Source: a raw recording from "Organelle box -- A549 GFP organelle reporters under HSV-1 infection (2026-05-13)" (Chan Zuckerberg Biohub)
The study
Live A549 human lung adenocarcinoma cells, each well carrying one GFP-tagged organelle marker, were left uninfected or given mCherry-tagged herpes simplex virus 1 (HSV-1) at MOI 3 and imaged by spinning-disk confocal.

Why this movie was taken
It is one of 16 infected fields with the MAP4 marker (8 uninfected fields, well D2, are the control), collected as a general imaging resource and not chosen for what it shows. Top left: GFP-MAP4 (microtubules), a maximum projection that may not span the whole cell depth. Top right: label-free phase reconstructed from brightfield, one plane. Bottom left: virus mCherry, which reports infected cells, one plane. Bottom right: Hoechst (DNA), one plane. There are 8 frames, at 0, 3, 6, 9, 12, 15, 18 and 21 h after virus was added; 0.352 µm per pixel. Contrast is fixed across the listed movies; fluorescence is reduced in size and shown at gamma 0.7, and the brightest parts can saturate. Bleaching, drift and focus are uncorrected. Cells may move, divide or detach unseen between frames. Fields of one well may overlap and are not independent replicates.

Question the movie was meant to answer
Over 21 h after HSV-1 is added, do the microtubule marker, cell shape, viral mCherry and nuclear DNA stain change, and if so when and in which cells?

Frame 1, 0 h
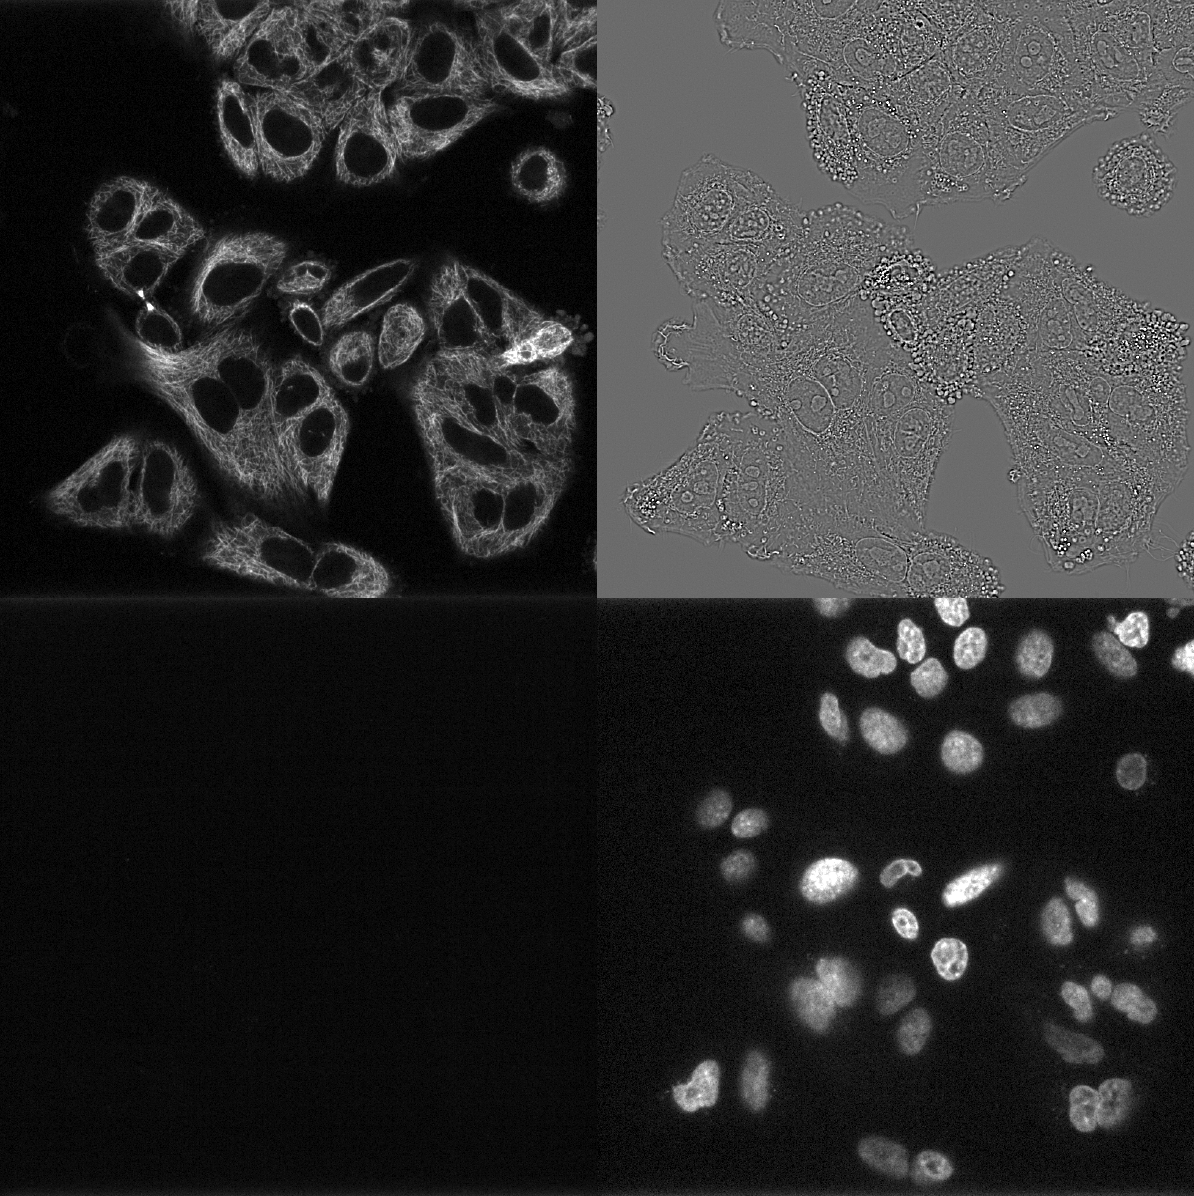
These A549 cells are epithelial, growing in flat islands and still undisturbed by virus. In each one, MAP4 binds along microtubules and stabilises them, so GFP-MAP4 shows the network as fine filaments curving around the nucleus and running toward the cell edge, while the nuclei are left as dark ovals. Two daughter cells on the left are finishing cytokinesis: the intense paired spots between them, with a nucleus on either side, are probably the microtubule bundles flanking a midbody.

That network is also a route for the virus. In other work, HSV-1 capsids ride dynein along microtubules to the nuclear pores and inject their DNA; the nucleus then becomes the site of viral transcription and replication, host chromatin is pushed aside, and cells often round up. The movie tests whether and when this happens here, cell by cell.

At 0 h mCherry is essentially at background, as expected before viral genes are expressed; it cannot show whether particles have already bound. Most nuclei are smooth ovals with mottled chromatin, and phase shows spread cells with nucleoli. The population is not uniform, though: a compact, MAP4-bright cell with blebs, an isolated round cell and a few small or crescent nuclei were present at the start, so such shapes alone cannot later be credited to infection.

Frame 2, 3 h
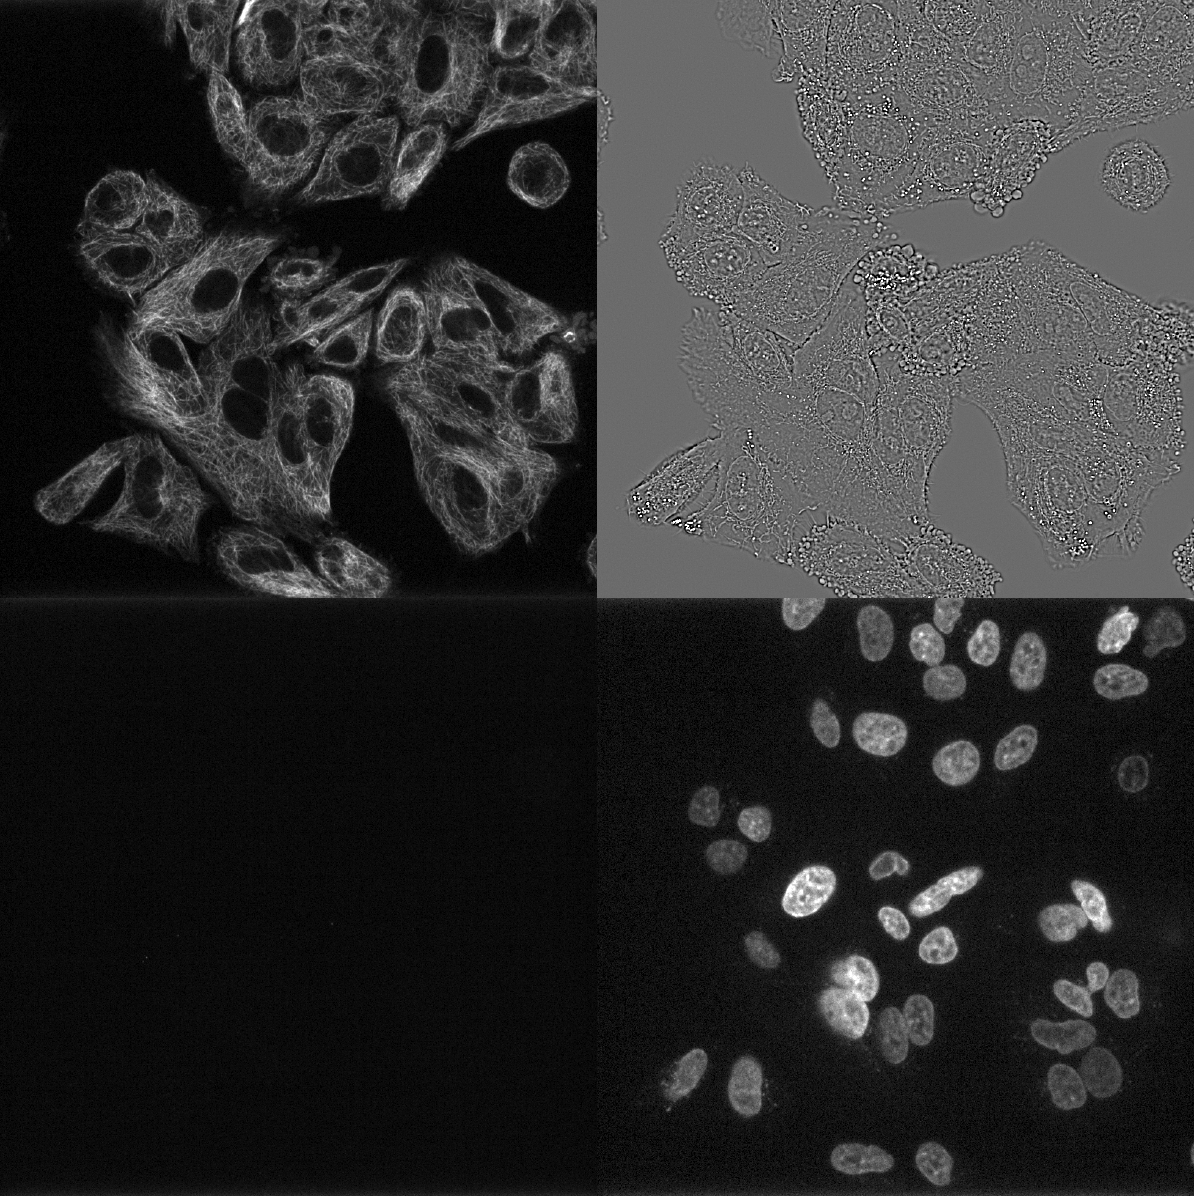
The cells are still behaving mostly like a motile epithelium, and viral protein is barely starting: mCherry stays at background in nearly every cell, but the isolated round cell is now just above it, and its dim nucleus hints at a rim. HSV-1 genomes may already be active in other nuclei too, since the tagged protein may be made later or its mCherry not yet be mature, so a dark cell is not necessarily uninfected.

The two daughters have moved on from cytokinesis. Their paired midbody spots are gone, and the lower one has elongated against the binucleate neighbour, whose broad MAP4-rich lamella it appears to overlie. That supports the midbody reading, though abscission itself was not caught. Elsewhere cells shift and reshape; at the lower left, one has narrowed and pulled away from its neighbour. The MAP4-bright, blebbing cell has lost most of its filament signal, leaving blebs and a small ring over a barely detectable, blurred nucleus. It may be dying, or rounding up out of the imaged depth; it looked abnormal at 0 h.

Filaments now cross several nuclei and chromatin looks crisper, probably because focus changed. No other nucleus shows clear virus-like chromatin displacement.

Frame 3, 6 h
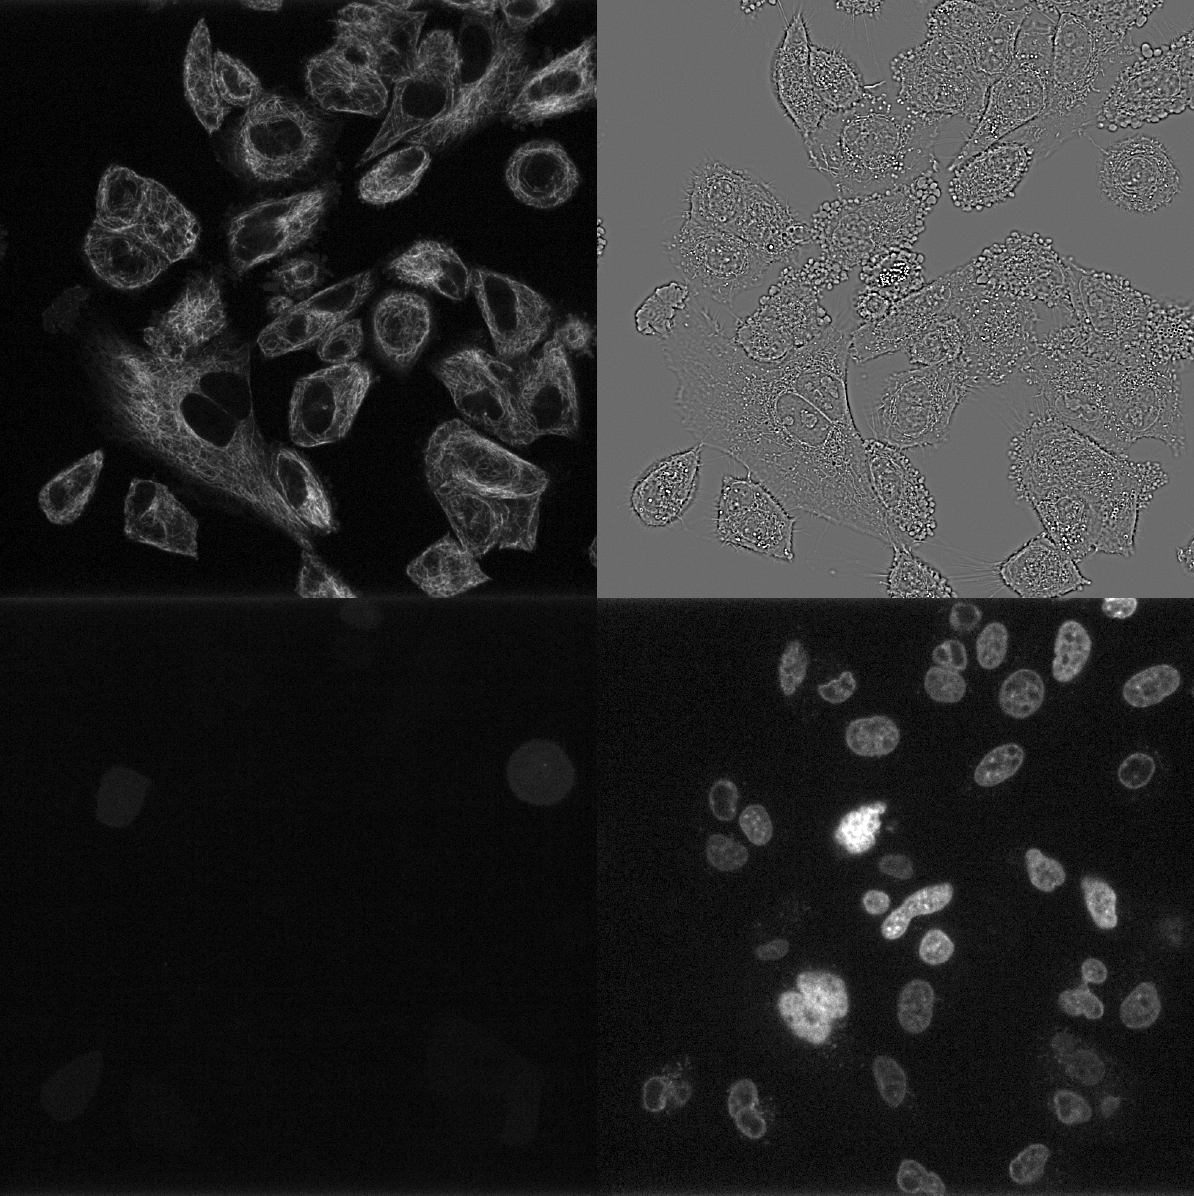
Infection has become visible and the epithelium is coming apart. Viral mCherry rises about fourfold over its background in the isolated round cell and appears faintly in one cell of the left-hand trio, the narrow cell at the lower left and a few others. The three named cells also have Hoechst confined mostly to the nuclear rim, probably because replication compartments are filling the interior and pushing host chromatin outward, as in other work (PMC6832731). The round cell's rim was already hinted at 3 h.

The contraction is wider than the mCherry. Many dark cells have pulled in, leaving gaps, retraction fibres and blebbed margins, and their MAP4 filaments have drawn into compact baskets around the nuclei; cells now cover about 50% of the field, down from 62%. Uninfected fields kept spreading over the same hours, so the contraction goes with the infected well, probably early infection with reporter still below detection, or signals from infected neighbours. The big binucleate cell stays spread and mCherry-dark, so timing differs between cells. At the right edge, a blebbing round body with MAP4 filaments and a blurred nucleus sits where the abnormal cell seemed to vanish, so that cell probably rounded up rather than died. One dark cell above the binucleate one has a very bright, clumped, ragged nucleus; early mitosis, dying or a viral effect are all possible.

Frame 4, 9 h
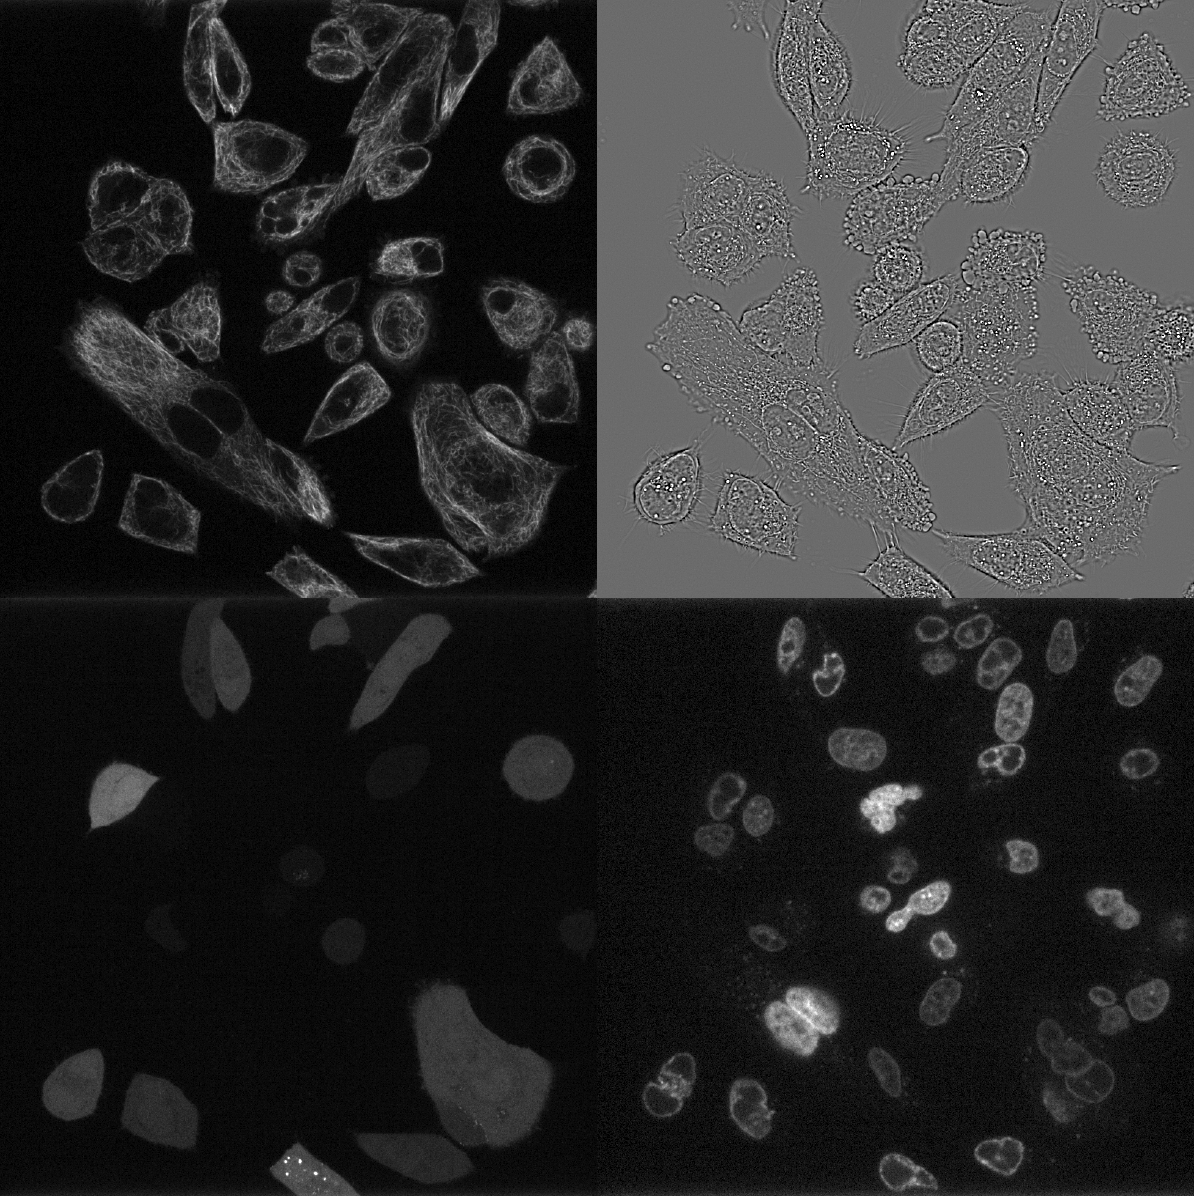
Viral protein synthesis has now taken off, but unevenly. mCherry is clearly brighter in the round cell, the trio cell and the two lower-left cells, and newly obvious in elongated cells along the top; other cells stay dark, probably through differences in genome dose or entry time. At the lower edge, one bright cell also has puncta near its nucleus, perhaps sites of viral assembly or protein aggregates.

Nuclear takeover broadly follows: more nuclei are hollow Hoechst rings, consistent with replication compartments displacing chromatin. In the lower-left cells MAP4 filaments have thinned over the interior and remain mainly near the edge, yet the microtubule network survives. At the lower right, two MAP4 territories that carried unequal mCherry at 6 h have become one large outline, with nearly even mCherry around three faint, rimmed nuclei, so virus-driven fusion is a real possibility, though overlap is not excluded. A dimmer cell with a fourth nucleus is tucked against it and stays separate.

Some cells have respread and bleb less, so the contraction is partly reversible in single cells even though the cells together cover slightly less of the field. Shape alone is therefore a poor infection marker. The binucleate cell narrows but stays dark. The ragged nucleus is now lobed amid interphase-like microtubules, making early mitosis less likely.

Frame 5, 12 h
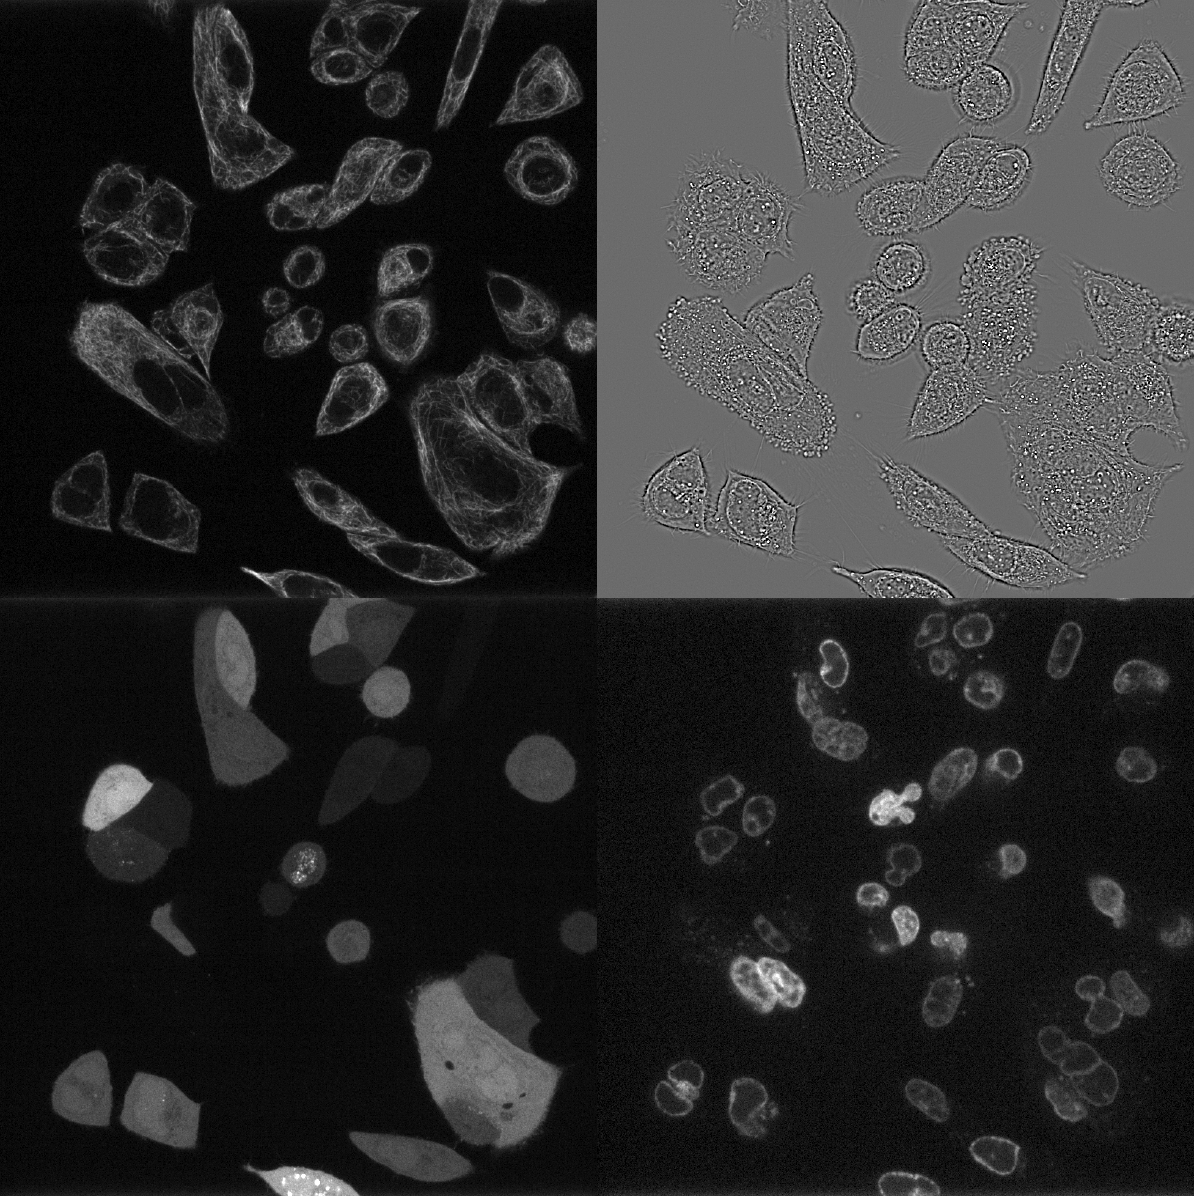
Viral gene expression has spread to most cells, but each runs on its own schedule. The two remaining trio cells and the small cell beside the binucleate one now make or strengthen mCherry, and all three trio nuclei are hollow Hoechst rings, consistent with growing replication compartments. Sharp mCherry steps between touching cells argue against free cytoplasmic mixing. Later entry, lower genome dose or cell-to-cell spread could explain the laggards.

The large lower-right cell has brightened nearly threefold and stays even around its three nuclei, over which mCherry is slightly stronger, as expected if they share one cytoplasm and the tagged protein enters nuclei. The dimmer cell tucked against it keeps its own lower level. Puncta have also brightened in a central round cell.

An elongated upper cell has probably retracted into the mCherry-positive ball nearby. MAP4 filaments persist, looped around nuclei in rounded cells, so the network is reshaped rather than lost. The binucleate cell has shortened and, though mCherry-dark, its chromatin is coarser and more rimmed, possibly early infection. The lobed nucleus remains bright in an mCherry-dark cell, its cause unresolved.

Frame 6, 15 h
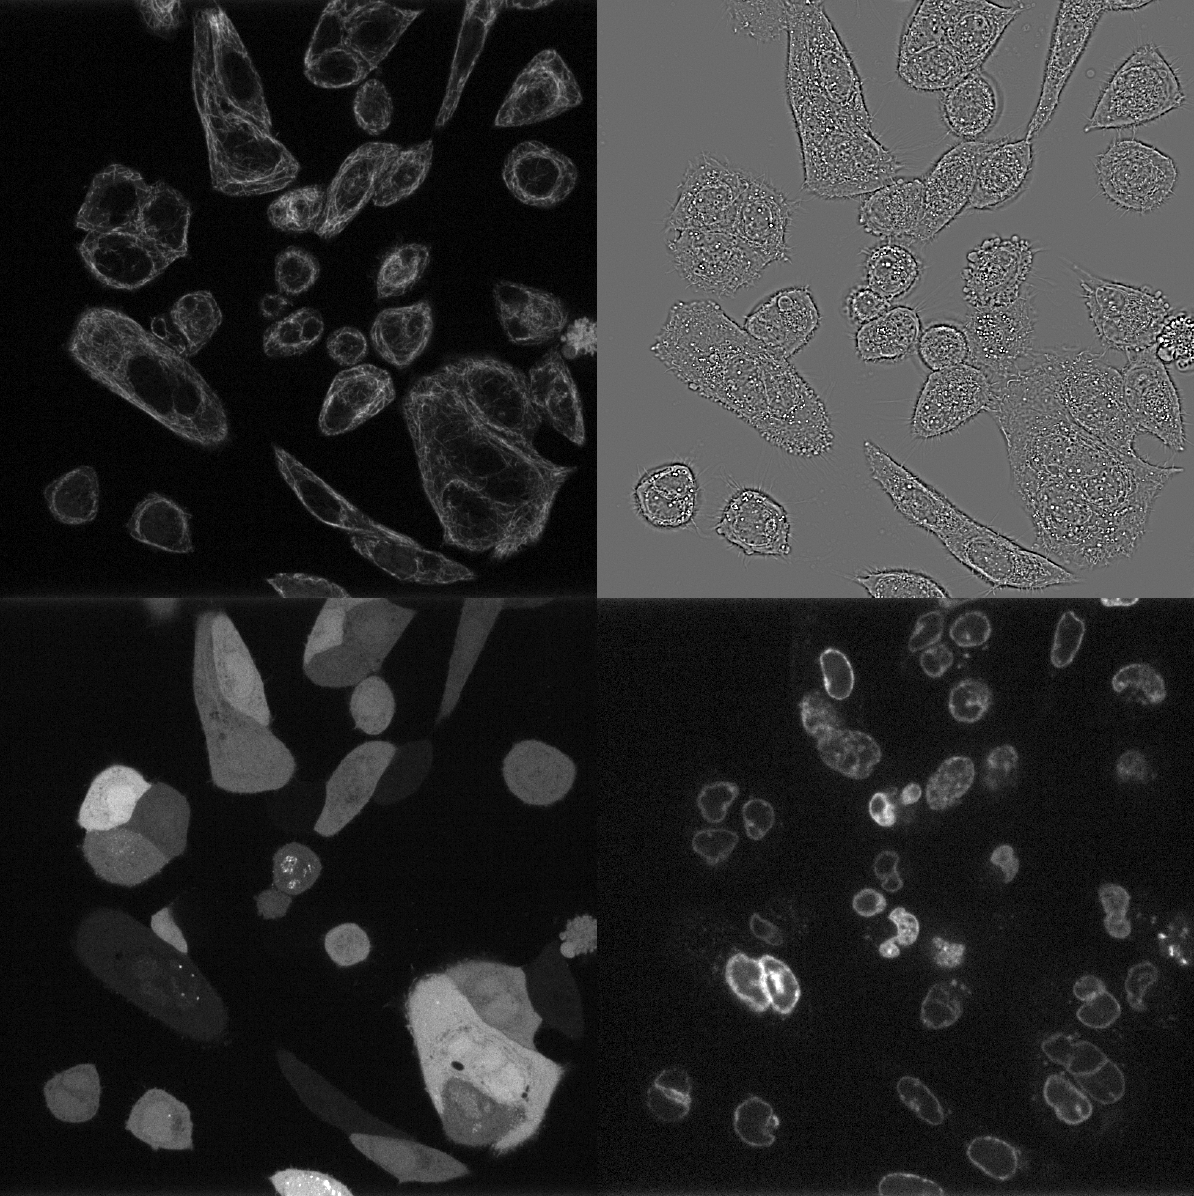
The slowest cells are now entering viral gene expression while one infected cell is dying. The binucleate cell makes faint mCherry with small puncta, and both its nuclei have smooth, bright Hoechst rims, supporting the early infection suspected at 12 h. There, chromatin reorganisation preceded detectable reporter. Elongated cells along the top, centre and lower edge also switch on or brighten, and touching neighbours still keep different levels.

In the brightest trio cell mCherry is now about 1.2 times stronger over the nucleus than in the cytoplasm, as already hinted in the large lower-right cell, so the tagged protein probably accumulates there.

The two lower-left cells have rounded up, drawing MAP4 into small baskets. Rounding thus followed hours of expression here, while the large cell stays spread. At the right edge, an mCherry-positive round cell has blebbed and its DNA has broken into bright clumps, resembling apoptosis. It sits where a blebbing cell has been since the start and is probably the same one, so its death need not be due to the virus alone.

The central cell with the bright lobed nucleus is now just above mCherry background. Other central cells remain dark although compact; stress, abortive infection or undetected expression could explain them.

